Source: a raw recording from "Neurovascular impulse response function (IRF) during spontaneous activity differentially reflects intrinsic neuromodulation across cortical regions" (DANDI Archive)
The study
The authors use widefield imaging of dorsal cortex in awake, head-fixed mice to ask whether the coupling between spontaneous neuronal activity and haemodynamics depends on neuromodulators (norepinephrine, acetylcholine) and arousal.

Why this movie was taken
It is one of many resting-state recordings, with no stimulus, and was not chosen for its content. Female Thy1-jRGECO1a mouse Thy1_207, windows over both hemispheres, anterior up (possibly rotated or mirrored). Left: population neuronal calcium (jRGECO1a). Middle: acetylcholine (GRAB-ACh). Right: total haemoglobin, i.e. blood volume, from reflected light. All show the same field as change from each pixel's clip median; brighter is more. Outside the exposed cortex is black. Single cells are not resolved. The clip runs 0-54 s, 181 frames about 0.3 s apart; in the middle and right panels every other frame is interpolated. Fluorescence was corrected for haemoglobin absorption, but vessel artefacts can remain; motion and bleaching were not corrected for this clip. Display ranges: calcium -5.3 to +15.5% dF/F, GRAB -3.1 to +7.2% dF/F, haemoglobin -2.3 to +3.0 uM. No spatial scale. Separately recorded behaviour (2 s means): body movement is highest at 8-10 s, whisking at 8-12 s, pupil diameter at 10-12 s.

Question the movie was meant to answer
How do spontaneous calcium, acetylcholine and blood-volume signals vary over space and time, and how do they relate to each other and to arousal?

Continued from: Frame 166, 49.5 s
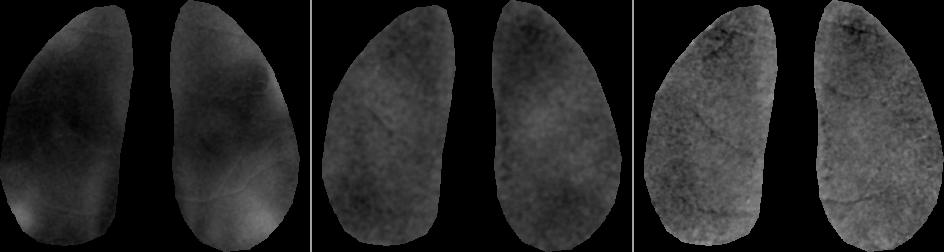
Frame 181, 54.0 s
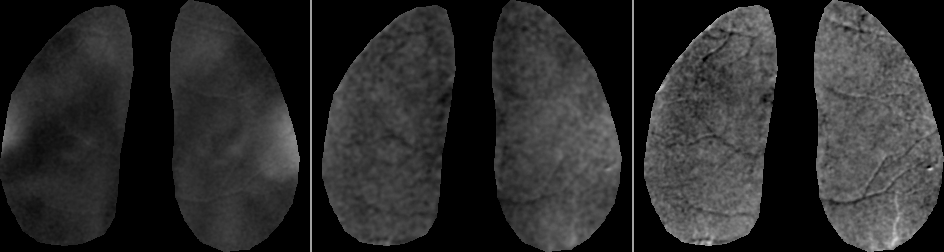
The cortex activates again, and acetylcholine does not rise with the firing. Pyramidal cells at both medial foci fire at 50.4 s, about 3% dF/F, between matched lateral silences, while acetylcholine is nearly 2% below its median, especially low anteriorly, much as during the bursts at 25.2 and 36.0 s. It returns to its median by 51.0 s. The foci fire slightly more strongly, though more diffusely, at 52.2 s, now with acetylcholine raised about 1% overall and 2% frontally. That rise comes as blood volume falls, which favours some release, but GRAB vessels partly copy haemoglobin, so the low at 50.4 s could be exaggerated.

Blood volume is broadly low at 49.8-50.4 s, rises first in frontal and anterolateral cortex by 51.0 s, is high nearly everywhere at 51.6 s, and drops again at 52.2 s as midline vessels empty. Lagged dilation may contribute, but this spread suggests pressure or venous change, and shows that weak firing alone cannot explain the frontal depletion at 49.5 s.

Quiet-state alternation then resumes: posterolateral populations fire at 53.4 s, most of the cortex falls silent at 53.7 s, and matched lateral sites fire at 54.0 s, more strongly in one hemisphere, as acetylcholine ebbs and blood volume stays somewhat below its median, apart from a filled posterior branch in one hemisphere.

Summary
Awake cortex showed one large arousal response within a quiet mode of rapid alternation. In the quiet mode, excitatory populations fired and fell silent regionally within a few hundred milliseconds, usually at matched sites in both hemispheres (16.8, 40.2, 54.0 s), probably through callosal or thalamic links. From 8.1 s, around the behavioural peaks, medial foci, probably sensorimotor, surged in both hemispheres and acetylcholine rose broadly, most frontomedially. Firing surged again at 9.9-10.5 s and ended by about 12.3 s. Arterioles probably dilated from 9.0 s, and branching vessels were strongly filled at 11.7 s, while frontal cortex was depleted at 10.2-11.4 s. A smaller surge at 15.3 s coincided with raised movement and whisking. The same foci also burst briefly about twenty more times (such as 3.0, 21.0, 28.8, 36.0, 39.0, 47.4, 52.2 s), mostly 1-3 s apart, some with short acetylcholine pulses, probably basal forebrain release. Only some fell in periods of raised movement, and the pupil did not clearly widen again, so calling them arousals is a guess. Outside the large response, regional firing relative to the rest of cortex led relative filling by about 0.6-1.2 s, most clearly laterally (36.6-37.8 s). Broad, rapid blood-volume swings (3.0, 15.0-15.6, 29.4-30.6, 51.6 s) more likely reflect pressure, venous emptying or displacement.

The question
Partly. Calcium is fast and regional, acetylcholine is slower, broader and frontomedially weighted, and blood volume combines lagged local filling with global swings. All three rose around the one large arousal bout (8.4-11.7 s), calcium and acetylcholine first. Medial firing and mean acetylcholine correlate strongly over the clip (r about 0.8), but much of that is this bout; outside it the correlation is about 0.5. Frontal depletion despite high acetylcholine at 10.2 s shows that acetylcholine alone does not set blood volume. Firing explains filling best at 36.3-37.8 s, but not at 51.6 s. Low acetylcholine during firing at 25.2, 36.0 and 50.4 s shows that the two can separate. One large bout, 2 s behaviour averages, acetylcholine and haemoglobin samples only every 0.6 s, vessel residue and unmeasured noradrenaline prevent firm timing or a test of whether neuromodulators change coupling.

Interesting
1. Frontal vessels emptied while mid-cortex stayed filled (10.2-11.4 s), refilled briefly at 12.0 s, then emptied again. Noradrenergic constriction may prevail where firing is weak. The pattern is clear, the cause uncertain: frontal refilling at 12.0 and 51.6 s shows that systemic or venous changes also matter. Test: image noradrenaline and arteriole diameter, block alpha-adrenergic receptors, and record blood pressure.

2. Brief medial bursts tended to coincide with emptying of a vein reaching the midline, which refilled within about 0.6 s (r about -0.35 at zero lag outside the large bouts), clearest at 3.0, 21.0, 39.0 and 52.2 s. Large midline veins lose haemoglobin at locomotion onset in other mice (PMC11931294), so small twitches may drive both, although breathing or displacement could too. Confidence is moderate for the association, low for the cause. These venous swings could also mask weak local dilation, which showed on average but not after single bursts such as 39.0 and 41.1 s. Test: fast accelerometer, respiration and venous diameter recordings aligned to each burst.

3. Matched sites usually fired together, yet one hemisphere often dominated, and an oblique posterolateral band fired alone at 47.1 s before a small patch followed at the other hemisphere's lateral edge at 47.4 s. Activity may start locally and spread through callosal or thalamic paths, or one-sided movement may drive it. Confidence is moderate for the asymmetry, low for the spread. Test: faster imaging with limb and whisker video, plus callosal or thalamic silencing.

